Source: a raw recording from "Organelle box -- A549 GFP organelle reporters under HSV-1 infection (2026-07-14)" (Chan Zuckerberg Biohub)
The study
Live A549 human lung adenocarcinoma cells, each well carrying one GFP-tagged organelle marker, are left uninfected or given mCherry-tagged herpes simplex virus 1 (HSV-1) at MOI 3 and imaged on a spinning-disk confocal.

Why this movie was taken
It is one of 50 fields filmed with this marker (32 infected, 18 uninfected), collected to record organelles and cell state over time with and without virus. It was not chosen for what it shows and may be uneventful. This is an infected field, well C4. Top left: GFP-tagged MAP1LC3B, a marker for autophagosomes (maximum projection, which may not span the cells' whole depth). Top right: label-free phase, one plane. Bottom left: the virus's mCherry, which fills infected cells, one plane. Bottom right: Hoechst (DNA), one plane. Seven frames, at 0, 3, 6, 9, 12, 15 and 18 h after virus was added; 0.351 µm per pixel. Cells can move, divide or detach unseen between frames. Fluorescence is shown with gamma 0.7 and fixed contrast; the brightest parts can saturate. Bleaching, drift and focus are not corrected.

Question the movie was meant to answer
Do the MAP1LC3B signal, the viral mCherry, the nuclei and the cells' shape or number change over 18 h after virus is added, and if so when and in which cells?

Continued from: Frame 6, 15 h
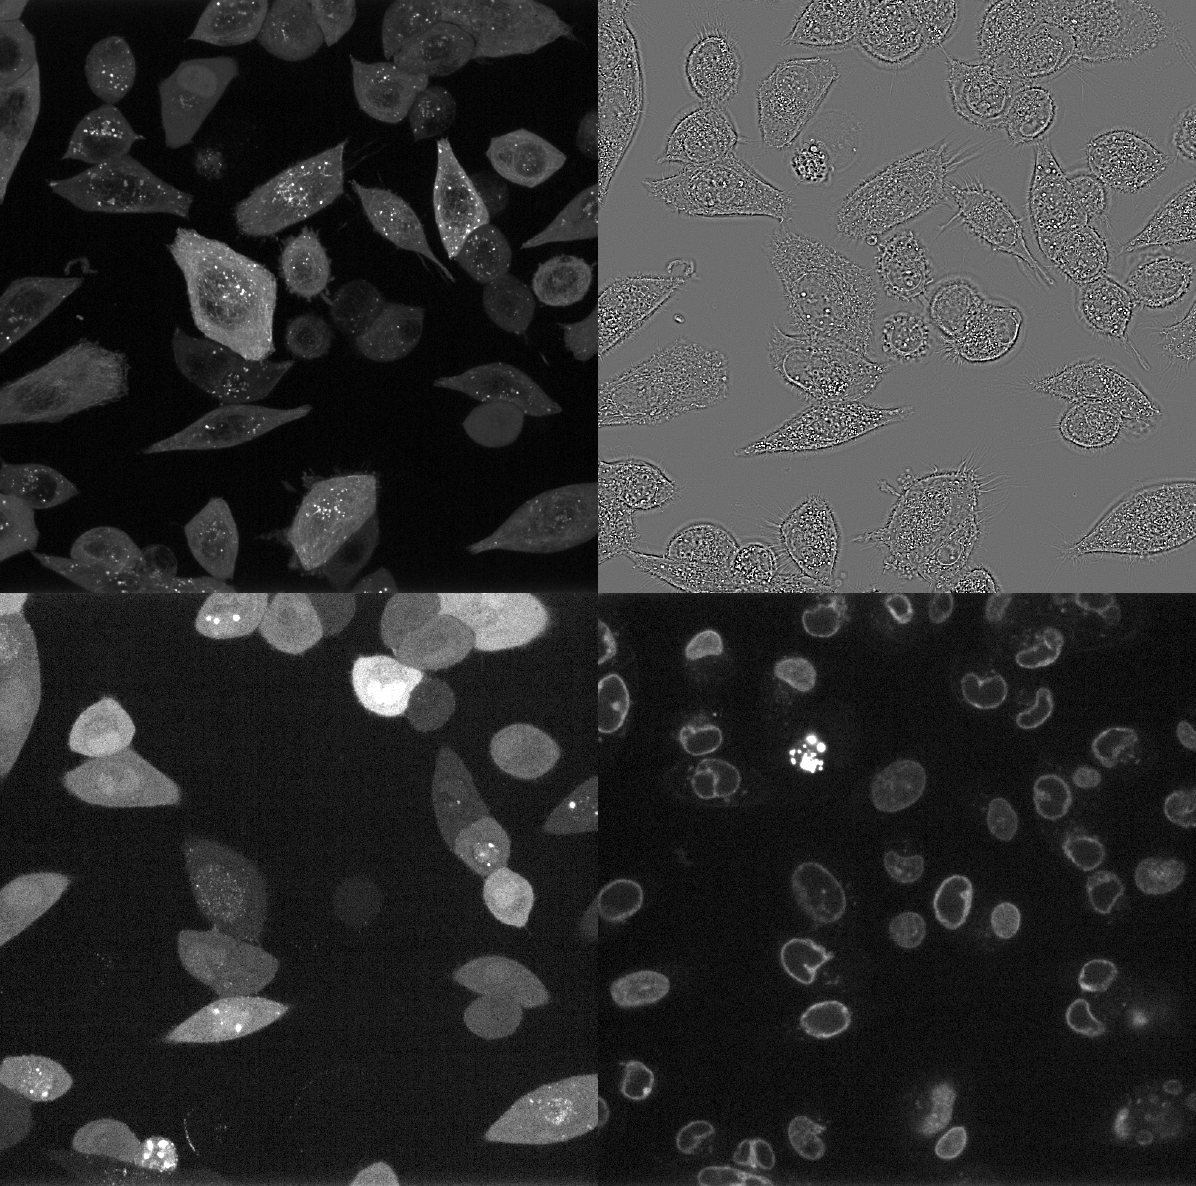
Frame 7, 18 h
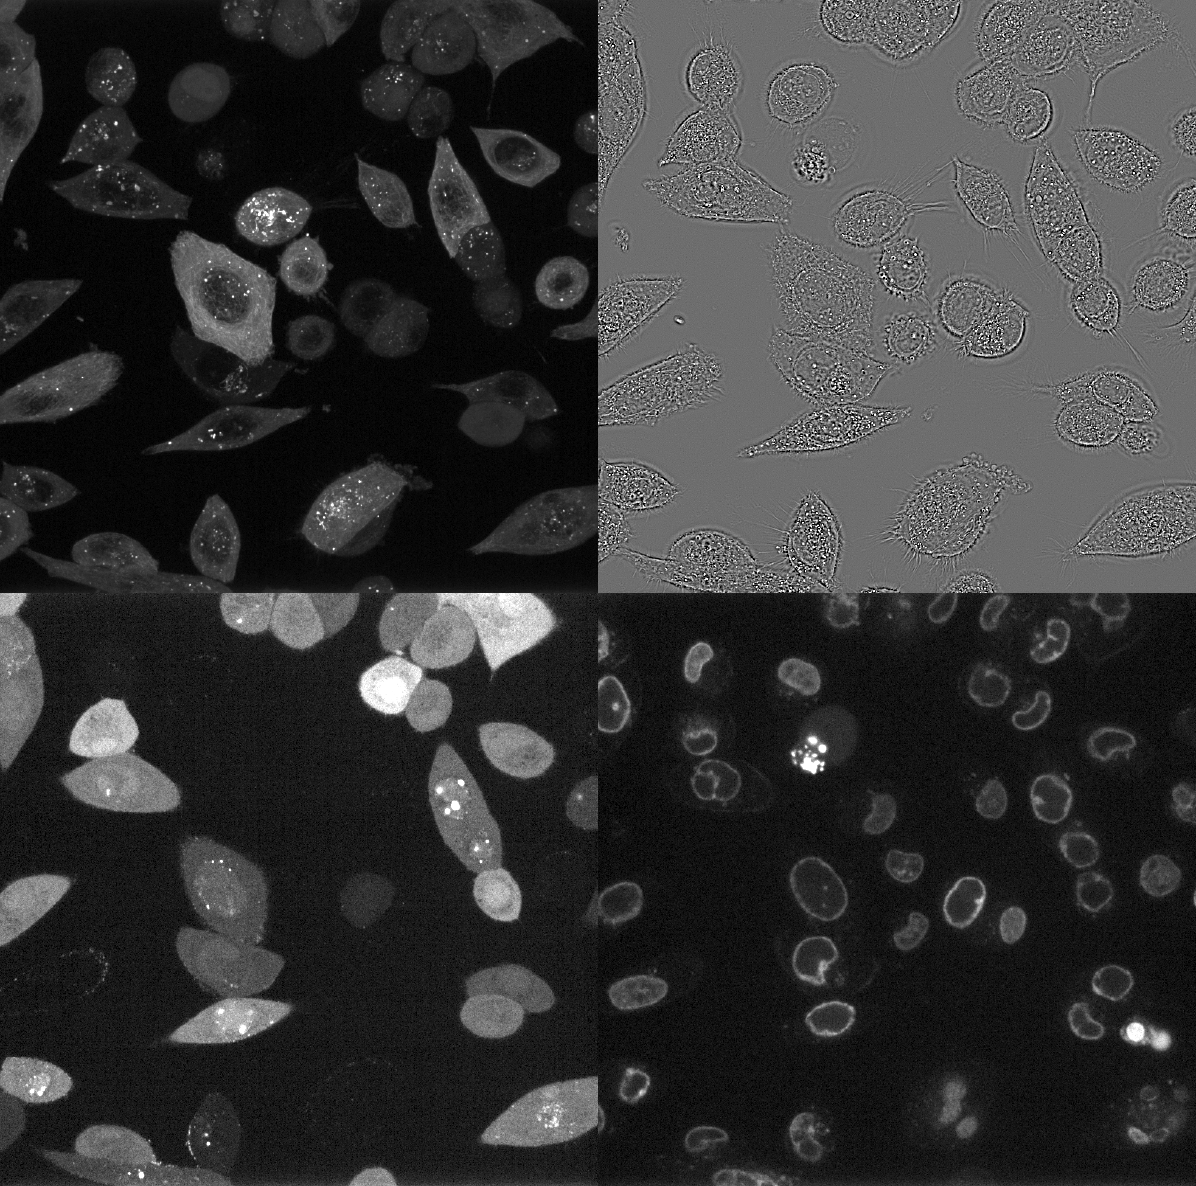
Infection is still advancing asynchronously, with late cells moving into replication and assembly. In the LC3-bright cell, mCherry has about doubled and its fine nuclear specks have given way to fewer, larger foci, many near the nuclear edge. The slender right-hand cell's mCherry has risen about threefold; it now carries large nuclear foci and matches its lower neighbour's mCherry. Fusion could explain that match, but their LC3 levels still differ, arguing against complete mixing. In both late cells the LC3 puncta signal falls by roughly half as mCherry climbs, yet the spindle cell, infected since 6 h, has bright puncta again. Puncta thus rise and fall within single infected cells, at different times. A lower-edge cell has also turned weakly positive.

mCherry specks now outline part of a broad, otherwise mCherry-negative cell at the left more fully, probably released virions or debris on its surface.

The central mCherry-negative cell has rounded, leaving retraction fibres, and its nucleus is indented. Its LC3 puncta are bright and crowded, though rounding stacks them.

One small, focus-filled infected cell at the lower edge has disappeared, probably detached. A fragmented, DNA-bright body lies beside the right-hand pair, probably a settled apoptotic cell. Most infected cells remain intact.

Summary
HSV-1 expresses and replicates its genome in the nucleus, while LC3 puncta report the balance between autophagosome formation and clearance. At 0 h the A549 cells formed a mostly joined sheet with basal puncta and no mCherry. By 3 h they were retracting and rounding, when only one newly rounded cell held a trace of viral mCherry. mCherry became clear in a minority at 6 h, reached about half the cells by 9 h and roughly two-thirds by 18 h, with late cells turning on at 15–18 h. In positive cells, host DNA moved to the nuclear rim and nuclear mCherry foci often formed, consistent with replication compartments and probably assembly. LC3 puncta rose and fell at different times in different cells: the spindle cell gained large puncta by 6 h, lost them by 9 h and regained them by 15–18 h, while the LC3-bright cell accumulated them before clear mCherry and lost about half their signal by 18 h. Several mCherry-negative cells gained them too. Some rounded cells re-spread by 9 h. Most infected cells were still intact at 18 h, despite scattered apoptosis and one probable detachment.

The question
Largely answered, except for LC3. Viral mCherry clearly rises, asynchronously, from 6 to 18 h. Nuclei change with it: rim-stained, dark-centred nuclei are clear at 9 h and common at 15–18 h, mainly in mCherry-positive cells, while negative cells mostly keep textured chromatin. Shape changes earlier, from 3 h, in positive and negative cells: cell cover falls from 64% of the field to 41% at 9 h and 30% at 18 h. Two other infected fields also retract, whereas three uninfected fields spread to 79–85% cover, so retraction goes with adding virus, although it also affects cells without detectable expression. Cell number does not collapse: nuclei in the plane stay near 34–40, while they increase by about a third to a half in the uninfected fields, suggesting that division largely stops; movement, overlap and one-plane DNA prevent exact accounting. LC3 changes cell by cell without one direction. Bright puncta per nucleus hardly change in this field; in the two other infected fields they rise and then fall, and the uninfected fields show no such rise. Rounding affects projected puncta, and puncta cannot report flux, so a viral cause for the LC3 changes is plausible but unproven.

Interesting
1. A small lower-edge cell lacked clear internal mCherry at 15 h, beyond a few specks, but had specks along one margin, then became weakly positive at 18 h. The LC3-bright cell likewise had margin specks at 12 h, with at most a trace inside, before clear mCherry at 15 h. These could be attached virions starting a later infection. Confidence is low: other speckled cells stayed negative through 18 h, and debris or earlier entry also fits. Faster imaging with entry-blocking antibody added after the first round would test this.

2. Fine nuclear mCherry specks in the LC3-bright cell became fewer, larger foci between 15 and 18 h. Small viral assemblies may coalesce or grow. The change is clear, the mechanism uncertain. Minute-scale volumes, ICP8 and capsid staining, and a viral polymerase inhibitor would help.

3. One dim cell kept LC3 enriched over its nucleus, with few puncta, and no detectable internal mCherry through 18 h, though it rounded. It may regulate LC3 differently, or carry cleaved GFP. The pattern is fairly certain, but any link to resistance is a guess from one cell. LC3 antibody staining, blotting for free GFP and scoring many such cells would test it.

